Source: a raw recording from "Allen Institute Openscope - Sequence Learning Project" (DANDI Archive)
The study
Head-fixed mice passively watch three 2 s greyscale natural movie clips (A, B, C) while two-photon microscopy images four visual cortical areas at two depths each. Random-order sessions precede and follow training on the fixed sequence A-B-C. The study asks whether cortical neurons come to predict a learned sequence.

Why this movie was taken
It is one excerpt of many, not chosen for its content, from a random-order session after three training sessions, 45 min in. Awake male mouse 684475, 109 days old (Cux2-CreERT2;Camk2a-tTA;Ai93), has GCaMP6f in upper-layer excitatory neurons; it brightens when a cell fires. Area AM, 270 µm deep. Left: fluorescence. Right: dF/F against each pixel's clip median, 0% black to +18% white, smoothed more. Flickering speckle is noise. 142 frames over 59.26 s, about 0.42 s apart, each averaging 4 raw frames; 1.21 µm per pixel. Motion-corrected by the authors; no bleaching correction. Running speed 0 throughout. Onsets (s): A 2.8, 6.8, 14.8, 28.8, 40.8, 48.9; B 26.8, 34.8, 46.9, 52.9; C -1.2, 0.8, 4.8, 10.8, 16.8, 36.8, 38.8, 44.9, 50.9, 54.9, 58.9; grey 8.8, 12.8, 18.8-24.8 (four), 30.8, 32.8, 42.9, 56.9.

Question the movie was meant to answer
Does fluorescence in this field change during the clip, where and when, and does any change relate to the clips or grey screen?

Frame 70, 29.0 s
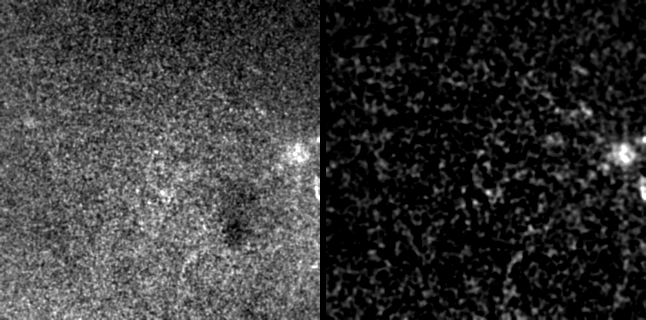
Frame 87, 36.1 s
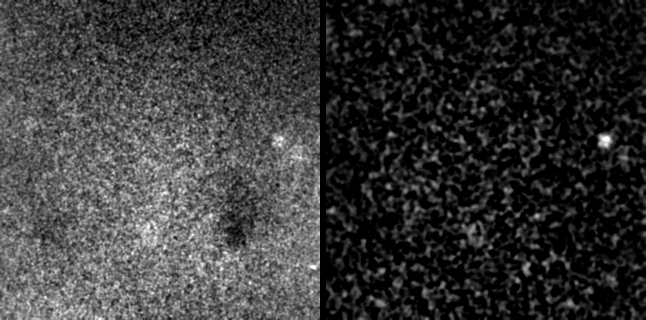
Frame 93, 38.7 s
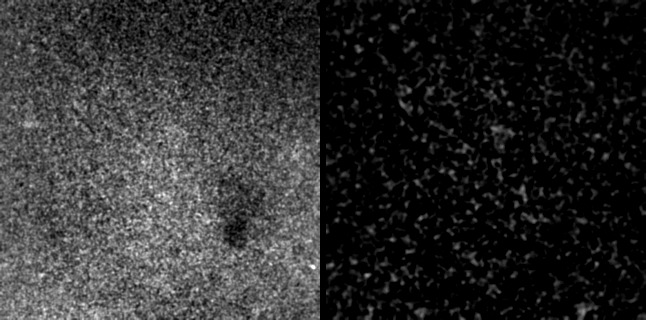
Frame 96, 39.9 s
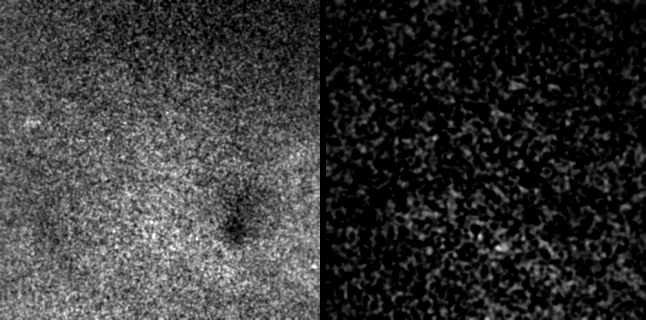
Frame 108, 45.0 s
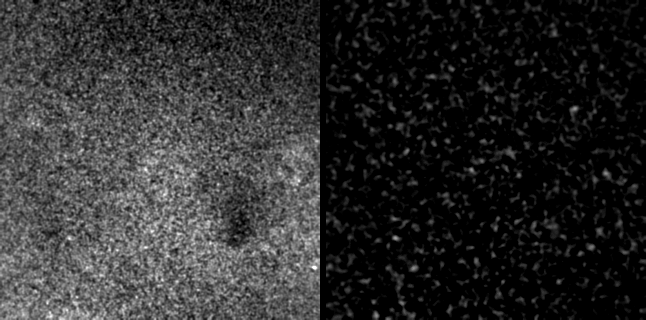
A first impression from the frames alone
One AM neuron fires at the same phase of all four B showings and at no other time. Seen: the soma brightens about 0.9-1.0 s into B at 27.7, 35.7-36.1, 47.9 and 53.8 s, and clears before or around the end of the clip. It is dark in every complete A, C and grey period. Inference: a passage of B shortly before 0.9 s probably drives it. It is not slaved to the neuropil, because the haze falls as it brightens at 53.8 s and it stays silent during the early-C lifts.

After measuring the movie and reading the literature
A visual neuron answers one movie clip
In one minute of recording, one cell in a mouse's higher visual cortex lit up in all four showings of one short movie clip and in none of 25 other presentations, as ordinary movie-selective neurons do; what in the clip drives it was not tested.

Three tests needed to name the cause could not be run: this cell over the whole session, the stimulus frames, and eye traces. What follows is therefore a firm observation and a probable, untested cause.

A small round cell near the right edge of this AM field lights up in 4 of 4 showings of clip B and 0 of 25 complete A, C and grey presentations. It peaks 0.9-1.4 s into B, at 11.5, 14.5, 5.5 and 10.8% above baseline against 1.4% noise. The third event is weak, z 3.9. The smallest B trial averages 4.4% and the largest other 1.5%. Allowing for the choice of site, stimulus and window, shuffled labels reach this score with p=0.0002.

Averaging four raw frames, the 0.42 s sampling and the fixed baseline cannot make a signal in one soma in four showings only; they limit timing and may blunt amplitude. Motion correction leaves under 0.6 px, and there is no bleaching. The one-minute excerpt is the real limit: it supplies only four B trials. The haze falls in the 53.8 s event as the first reader said, but is slightly up in the first two. One onset is already visible at 0.5 s.

Similar cells exist elsewhere in the data: a V1 site responds in 11 of 12 B and 0 of 17 others, and a PM site in 5 of 5 and 0 of 24, both in one other mouse. Against generality, neither other AM movie of this mouse has a B site above shuffle: day 108 has none for any stimulus, and the day 101 candidate fires in 4 of 7. The cell itself could not be followed: planes differ, and small B-linked rises at its place on day 101 remain undecided beside a bright neighbour.

Clip tuning is the best reading. A learned out-of-order signal is not excluded for this cell, because none of its four B follows A, but nothing requires it: no response appears when B was due after A (0 of 6). An eye movement is not excluded, though none of the other 5 sites follows B.

The record read reports no such result and no paper was found. The nearest paper opened, PMC10619982, finds 97% of AM-PM neurons movie-tuned in spikes; PMC8397750 shows timed, gain-variable episodes in V1. Nothing is left as new beyond one clean example.

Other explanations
1. Chance timing. For: four B trials, picked after looking. Against: familywise p=0.0002, best of 142 shifts. About 1%; the shuffle treats trials as exchangeable.
2. Neuropil, motion or focus artefact. For: dim field, weak third event. Against: ring subtraction, shifts under 0.6 px, local soma shape, silence in high-haze C. About 1%.
3. Eye movement, pupil or arousal tied to B. For: no eye data; running 0 throughout cannot exclude it. Against: 0 of the other 5 sites follow B. About 6%.
4. Learned out-of-order signal. For: 2 B follow grey, 2 follow C, 0 follow A, so context is confounded here. Against: no response when B was due after A (0 of 6; -0.4 to 0.9%). In V1 the B site fires after A (1 of 1) and after B (3 of 4), and in PM after B (2 of 2), but B after B is also out of order, so this only shows that those cells do not need it. About 3%.

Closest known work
Nearest, opened: PMC10619982, Purandare and Mehta 2023: 97.1% of AM-PM putative excitatory neurons were movie-tuned, firing in specific movie segments, also in stationary mice; it cites about 40% by calcium imaging (de Vries et al. 2020, not opened). Same: area group including AM, passive mouse, one movie segment. Differs: Neuropixels spikes and a repeated longer movie, not 2 s clips in random order after sequence training.
Opened: PMC8397750, Xia et al. 2021: V1 layer 2/3, sparse timed episodes (median 0.66 s), stable timing, unstable gain. Differs: V1, GCaMP6s, over weeks.
Abstract only: PMC10849505: sequence learning and omission responses in V1 layer 2/3; differs in area and stimuli, and no omission response is seen here.
Left as new: only this one cell and these clips; no new phenomenon.

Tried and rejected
Matching the cell to days 108 and 101: fields registered (shifts 4,2 and 8,-3 px; aligned correlation only 0.57 and 0.48). Day 108: max z 2.7, no soma. Day 101: rises in B 2.8 and 14.8 (z to 4.9), but correlation 0.44 with a bright neighbour; these two peaks came while the neighbour was near baseline, so bleed does not fully explain them. They could be this cell, B after A and B after C, and I leave them undecided. Planes differ (the patch is a crisp soma on day 108), so absence says nothing on tuning.
An earlier claim that the kind repeats in this mouse's pre-training AM was dropped: it fails the shuffle.
Omitted-B response after A: none, 0 of 6. Two runs failed on a software argument and were repeated.

